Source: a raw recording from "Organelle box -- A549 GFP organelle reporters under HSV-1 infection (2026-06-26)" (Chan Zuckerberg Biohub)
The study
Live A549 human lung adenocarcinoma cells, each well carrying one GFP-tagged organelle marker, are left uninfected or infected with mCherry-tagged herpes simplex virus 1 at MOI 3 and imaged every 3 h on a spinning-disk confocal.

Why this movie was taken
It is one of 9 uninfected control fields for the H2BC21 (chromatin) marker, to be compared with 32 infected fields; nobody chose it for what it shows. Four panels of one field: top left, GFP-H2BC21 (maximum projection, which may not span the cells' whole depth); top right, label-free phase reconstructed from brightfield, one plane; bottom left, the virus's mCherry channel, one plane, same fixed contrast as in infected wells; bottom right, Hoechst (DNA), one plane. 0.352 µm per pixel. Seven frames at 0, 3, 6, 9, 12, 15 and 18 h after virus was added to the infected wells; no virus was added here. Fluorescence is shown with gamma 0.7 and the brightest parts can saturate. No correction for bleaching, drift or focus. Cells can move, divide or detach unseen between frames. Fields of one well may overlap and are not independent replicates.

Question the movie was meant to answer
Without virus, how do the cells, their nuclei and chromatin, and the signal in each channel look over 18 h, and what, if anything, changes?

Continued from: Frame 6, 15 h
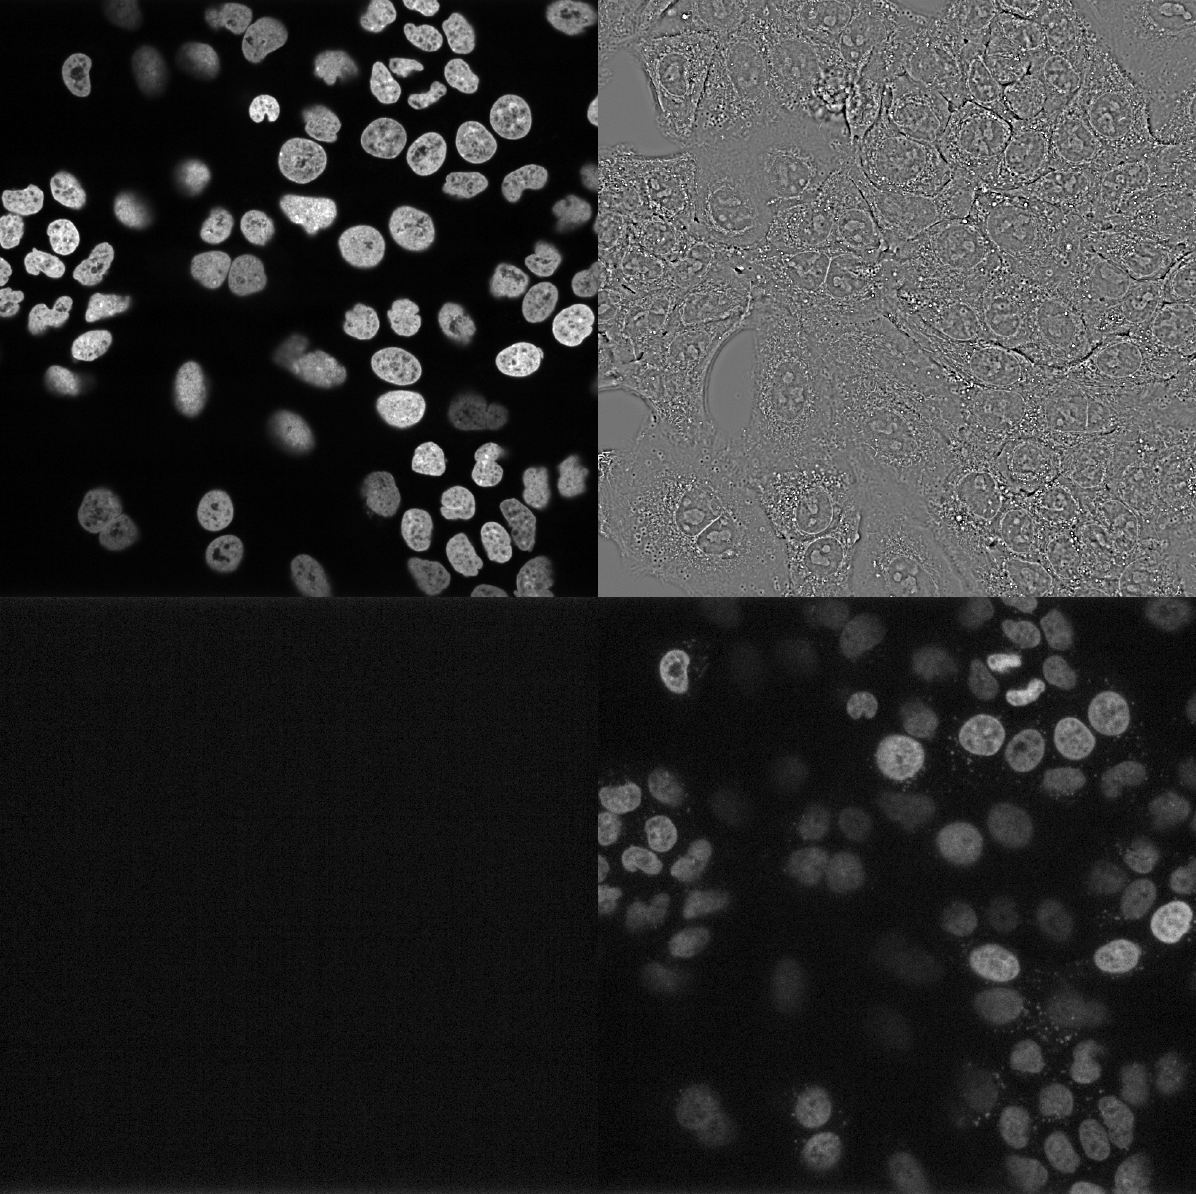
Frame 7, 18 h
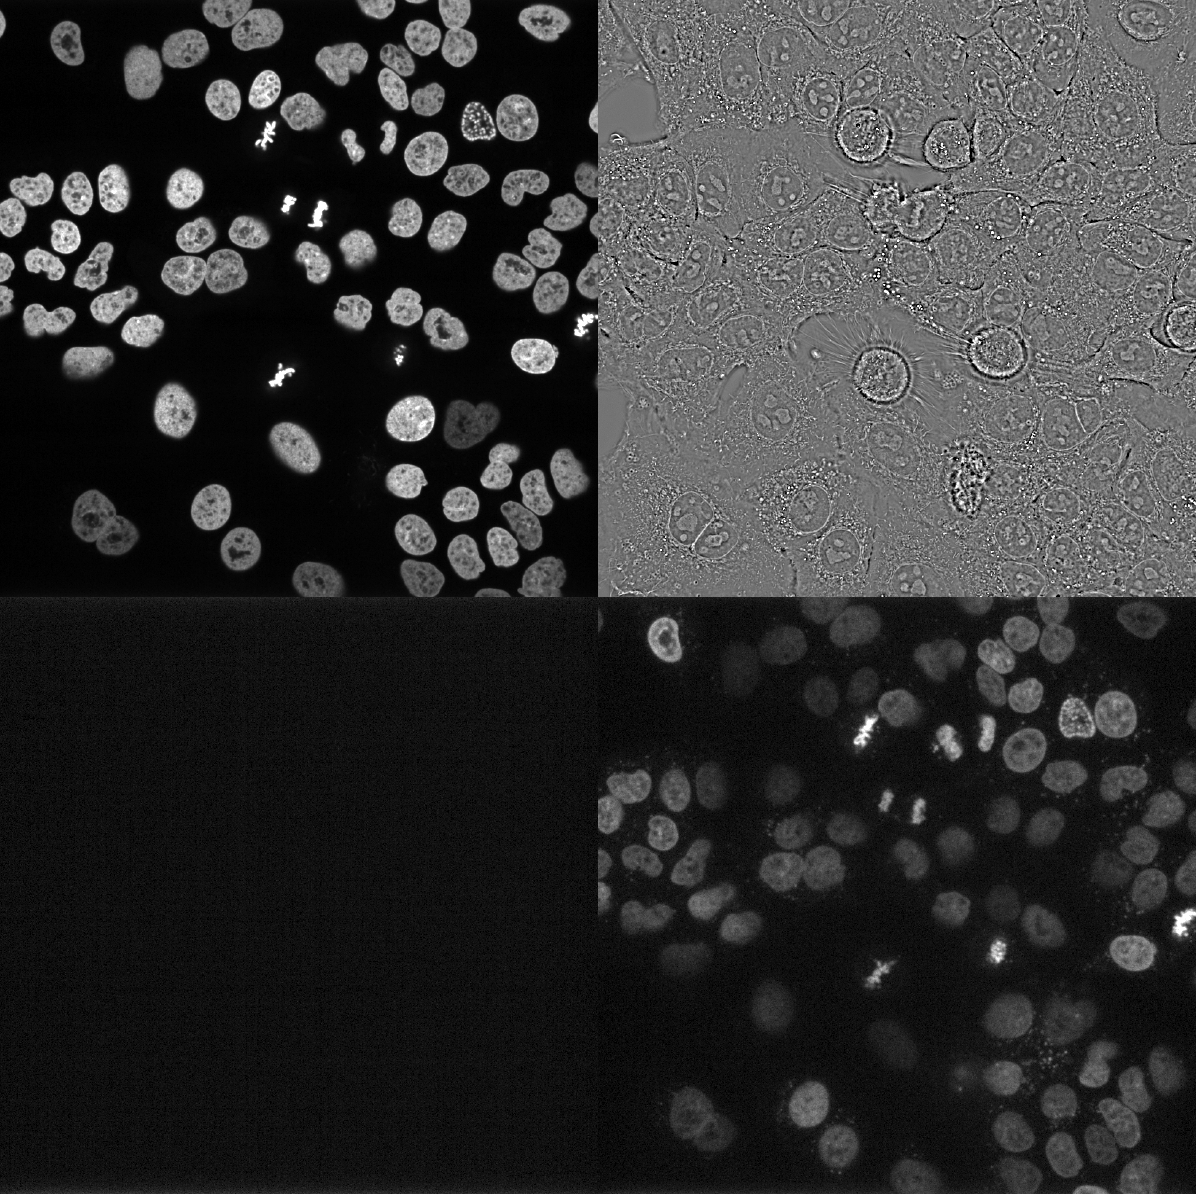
More cells are caught in mitosis here than in any earlier frame, at least five at once. Several large nuclei from 15 h, some Hoechst-bright and probably in G2, are now condensed chromatin inside rounded cells. Four cells hold ragged plates or clusters, probably prometaphase to metaphase, and retraction fibres still anchor some. A fifth has separated its chromatids into two compact plates and pinched into two blebbing lobes, so it is in late anaphase with cytokinesis under way. A small, Hoechst-bright pair near the top is probably in late telophase. In the centre, two large nuclei have given way to four smaller ones, divisions probably completed unseen. A granular, angular nucleus near the top may be in prophase, although its cell has not rounded and it looks smaller than its likely 15 h precursor. Partial synchrony from plating could explain the clustering, but one field cannot show it.

A cell at lower right has probably died: its dim nucleus has given way to a dark, granular body with only faint H2B and Hoechst. By contrast, the ambiguous 15 h nucleus seems to have re-expanded beside a probable sister, favouring mitotic exit over death.

Mottle has returned in central nuclei, supporting focus as the earlier cause. mCherry stays at background, so condensation, rounding and occasional death all occur without virus.

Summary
A549 cells grew as a dividing epithelial sheet for 18 h without virus. Between divisions, H2B-packaged chromatin kept its mottle and nucleolar gaps. At mitosis, cells condensed their chromosomes, rounded up on retraction fibres, separated their chromatids, then decondensed and re-spread. In other work, CDK1 activity and its reversal drive this cycle. One cell was in anaphase at 0 h and had two interphase nuclei by 3 h. Two more were condensed at 6 h and had apparently divided by 9 h, when crescent-shaped nuclei at left suggested further divisions. Small nuclear pairs kept replacing large nuclei from 9 h on, and at least five cells were in mitosis at 18 h, one of them already pinching in two. The field went from roughly 55 nuclei to nearly 90, mostly through division, although migration across its edges also contributes. Spreading cells closed nearly all the open substrate, from about a fifth of the field to about 1%. One cell at lower right had probably died by 18 h. H2B mottle that faded at 15 h largely reflected focus, because it returned. Hoechst did not recover: a typical nucleus lost over half its signal by 18 h, while H2B fell by only about a tenth. Nuclei that never divided also dimmed, so bleaching or dye loss is likely, with sharing between daughters and focus adding to it.

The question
The movie answers most of it. It clearly shows that mCherry stays at background in all seven frames, that interphase chromatin nearly always stays mottled, and that condensation and rounding belong to normal division (0, 6, 9 and 18 h). What changes is cell number, crowding, nuclear size and shape, and Hoechst brightness, plus one probable death at 18 h. The same Hoechst decline appears in two other uninfected fields of this well, so a fall in Hoechst alone would not show a viral effect. Some uninfected nuclei have large central H2B gaps, probably nucleoli (upper left and bottom at 15 and 18 h), so a gap alone would not prove a viral replication compartment. In an infected field, by contrast, most nuclei were hollow, with H2B confined to the rim, and mCherry filled many cells by 18 h; margination of host chromatin is known from other work (PMC5378911). Division rates and the exact cause of the Hoechst loss remain unresolved: frames are 3 h apart, Hoechst is one plane, and fields of one well are not independent.

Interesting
First, the cell that died at lower right can be followed as one undivided nucleus from 0 to 15 h, lobed and dim, with small chromatin bodies beside it in the earlier frames. Chromosome missegregation or nuclear damage may have preceded death. The tracking is fairly clear; the link to death is one case, with low confidence. Faster imaging with a caspase reporter and cGAS or γH2AX staining would test it.

Second, two nuclei at lower left stay pressed together from 3 to 18 h without dividing, while many neighbours divide. They could share one cytoplasm after failed cytokinesis, or be two slow-cycling neighbours. The probable daughters of the lower 6 h mitosis also stay flattened together from 9 h, so such contact can follow a division and does not itself prove binucleation. A membrane marker, DNA content and FUCCI would separate these.

Third, small Hoechst dots lie outside nuclei, especially near the large lobed nucleus at right, without matching H2B. They could be mitochondrial DNA, dye in lysosomes, debris or mycoplasma. The dots are clear, their identity is not. TFAM and LAMP1 staining, an unstained control and mycoplasma PCR would tell.

